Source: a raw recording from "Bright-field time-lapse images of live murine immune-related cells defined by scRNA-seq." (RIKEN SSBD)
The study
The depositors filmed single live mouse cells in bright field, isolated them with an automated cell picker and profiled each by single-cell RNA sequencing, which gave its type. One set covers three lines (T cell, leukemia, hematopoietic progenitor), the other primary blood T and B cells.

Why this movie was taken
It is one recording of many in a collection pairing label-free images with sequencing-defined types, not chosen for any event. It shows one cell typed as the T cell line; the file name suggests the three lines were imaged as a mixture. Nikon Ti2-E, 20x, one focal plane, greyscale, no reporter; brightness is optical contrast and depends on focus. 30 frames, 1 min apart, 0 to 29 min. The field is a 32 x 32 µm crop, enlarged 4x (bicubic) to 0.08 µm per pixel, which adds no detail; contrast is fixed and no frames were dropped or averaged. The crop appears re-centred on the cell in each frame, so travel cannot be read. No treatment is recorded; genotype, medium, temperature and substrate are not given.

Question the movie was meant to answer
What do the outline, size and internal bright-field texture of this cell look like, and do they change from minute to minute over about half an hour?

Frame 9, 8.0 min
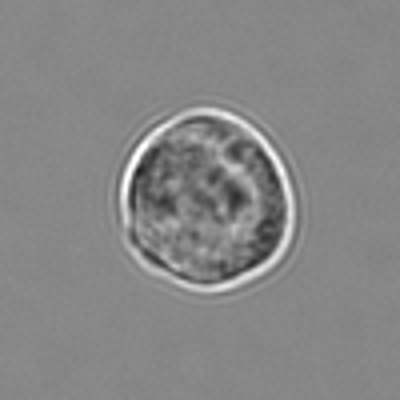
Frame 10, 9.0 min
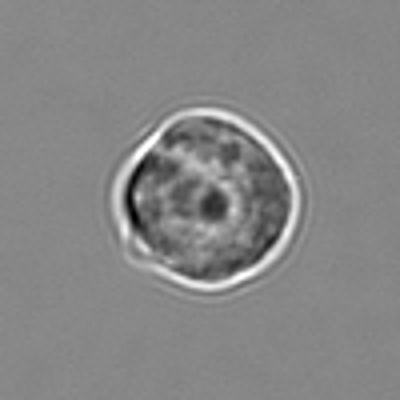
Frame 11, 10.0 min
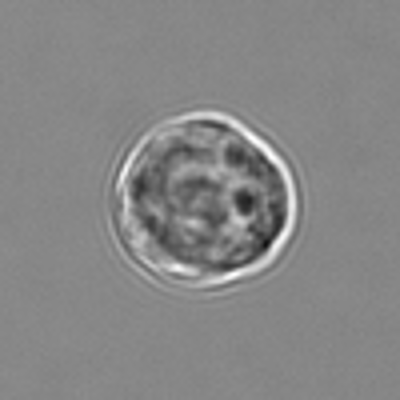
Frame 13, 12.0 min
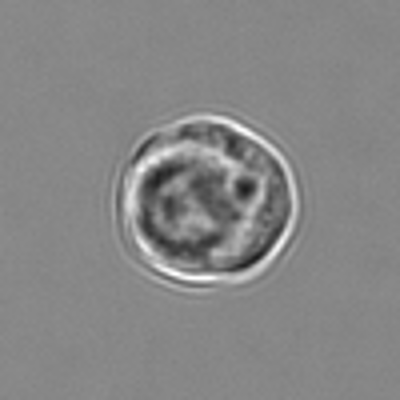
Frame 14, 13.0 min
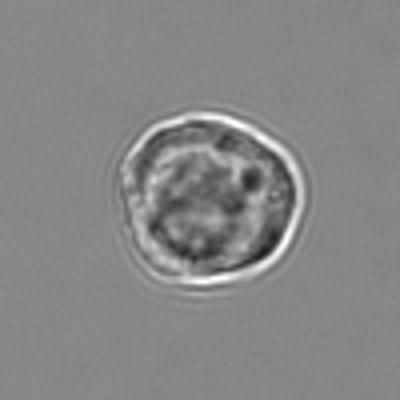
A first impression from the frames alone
The cell has no stable front, but its cortical activity may still be biased toward the side where the nucleus sits. Seen: most large bulges, pale margins and thin edges from 8 min on fall on the same half of the cell (pocket at 8-9, pale crescents at 10 and 15, bulge at 13, rounding at 18, lobe at 19-23, margin at 25, pocket at 26 min). When the nucleus can be seen (12-14, about 19-23, 29 min) it lies toward that half. Exceptions are the bulge at 6 min and the basal notches at 26 and 29 min. Known: nuclear position and cortical weakness can be coupled in amoeboid cells. Inference: the cell may have a latent polarity, with the nucleus thinning the cytoplasm or loading the cortex on that side, so 'no front' may be too simple. A nuclear margin lying under the membrane could also look like a pale pocket and create part of the bias.

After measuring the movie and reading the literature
T cell edge moves more on one side
One rounded T cell bulged somewhat more on its left side, where its nucleus lay late in the film, but whether the nucleus has anything to do with it could not be tested in this cell, and the one other T cell with a clearly visible nucleus showed no such link.

What could not be tested comes first. The idea that activity follows the nucleus needs edge movement plotted around the nucleus in many frames and cells. In this movie the nucleus is clear in 5 of 22 frames, and it then lies on the left, the side where several other cells also look optically different. Only one other movie allowed the test.

The observation itself largely holds for this one cell. Tracing the outline two ways, I found 54-56% of all edge movement on the left/lower-left half from frame 9, and 64-67% of large movement, meaning above what a near-still cell shows. The lean does not depend on any single interval, although three of 21 intervals carry 37-52% of it. Tests respecting minute-to-minute correlation give p from 0.006 to 0.16, so the statistics are moderate.

Imaging explains some of it. Rims are dim on the left in 3 of 4 other cells, and a near-still leukemia cell shows a lean at 207 deg. But only that 1 of 4 shows a leftward edge bias by both traces, and its movement amounts to just 11-29% of the main cell's variance; removing it leaves the lean in place. I therefore no longer treat imaging as the main cause, though trace error at dim rims may add more than a still cell reveals.

The nuclear link remains unproven. In plate16_58, a cell of the same line with a nucleus 1.8 um off-centre throughout, overall movement shows no preference for the nuclear side (0.008-0.010, errors about 0.02). Its large movements give 0.02 on one trace and 0.13 with an interval of -0.08 to 0.33 on the other, too wide to close the matter. In the main movie the later frames project positively on the nucleus, as the first reader said, but nucleus and left side are confounded there. In the first frames, with the nucleus candidate up-left, the pale rim points about 120 deg away, while large-movement projections disagree between traces (-0.10 and +0.54).

My reading is an ordinary asymmetry of one bulging cell, partly inflated by imaging, with cause and mechanism untested. The record reports nothing on this. The nearest paper opened, PMC12307229, ties nuclear position to the front of migrating leukocytes, not to bulging in rounded cells. What is new is only one more unevenly bulging T cell, so the score stays low.

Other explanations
1. Camera-fixed optical or tracing bias as main cause: about 30%. For: rims dim on the left in 3 of 4 other cells (left/right 0.54, 0.83, 0.64; the fourth 1.09); the near-still cell leans 207-208 deg on both traces (p 0.003, 0.011) and at four thresholds; locally dim rim goes with larger traced movement, r=0.085-0.227 on the rim trace in 5/5 cells, weaker on the outer (0.058-0.120, significant in 3/5). Real thin bulges would give that too. Against: the still cell's movement equals only 11% (rim) or 29% (outer) of the main cell's variance, and subtracting it leaves the lean (0.190 at 179, 0.187 at 249); edge lean by both traces occurs in just 1 of 4 others. I first held this as the main cause and lowered it.
2. Nuclear margin or out-of-focus lobe mimicking a pale pocket: about 10% as main cause. For: rim traces cut inward at pale margins. Against: the outer contour also leans.
3. True nucleus-linked cortical bias: about 10%. Against: in plate16_58 (nucleus at 20 deg, 1.77 +/- 0.29 um off-centre) projection of all movement is 0.010 +/- 0.021 and 0.008 +/- 0.024, half share 0.50-0.51, n=22. For/inconclusive: large movements there give 0.021 (CI -0.03 to 0.09) rim but 0.134 (CI -0.08 to 0.33, half share 0.56) outer, so a link in rare large bulges is not excluded.

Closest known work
Nearest opened: PMC12307229 (passages): leukocytes usually migrate with the nucleus forward and place it behind the centrosome in tight spaces. Same: nuclear position tied to a front. Differs: migrating, confined, labelled cells; here a rounded cell with no readable travel.
PMC5532237 (opened): Dictyostelium bleb sites predicted from outline geometry, with review of cortex and linkers. Same: spatial bias of bulges. Differs: outline, not nucleus; chemotaxing under agarose.
PMC7028084 (opened, passages): Arp3-depleted mouse T cells are rounder and bleb at the leading edge. Same: bulging mouse T cells. Differs: perturbed; no nuclear axis in the passages read.
PMC9337749 (opened only at 'nucleus'/'nuclear position'): bleb review; nucleus appears as a confinement sensor.
PMC2808253 (abstract only): T cells without microtubules move by blebbing with reduced persistence.
Left as new: only the uneven bulging of one rounded, untreated T-line cell, a new instance of known behaviour. No opened text reports bulges biased to the nuclear side of a rounded lymphocyte, and this movie does not establish it.

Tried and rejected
Imaging bias as the main cause: lowered after a check. Rim trace alone: cuts in at pale margins, so kept only beside an outer contour. Automatic nucleus circle in main: unreliable, only visually plausible frames used. Flat-fielding rim brightness by other cells turned the pale direction to 331 deg; not clean, but it counts against a robust pale-side bias. Threshold 800 crashed; rest rerun. In plate16_58 debris touched the contour, so intervals 1-4 and 8-10 were dropped. Positive control on main-movie data: 0% modulation 2/60 detected, 15% 39/60, 30% 60/60; it tests the statistic, not the tracing.
Could processing produce it? Frames were not averaged or dropped. The 32 um re-centred crop hides whole-cell displacement, 4x bicubic enlargement adds no detail (0.32 um true pixels, near the mean movement), and a single focal plane can turn tilt or height change into apparent edge change. Re-centring alone should not give a fixed angle, but a fixed optical asymmetry in the raw data can give part of it. Illumination direction cannot be measured from the crops.

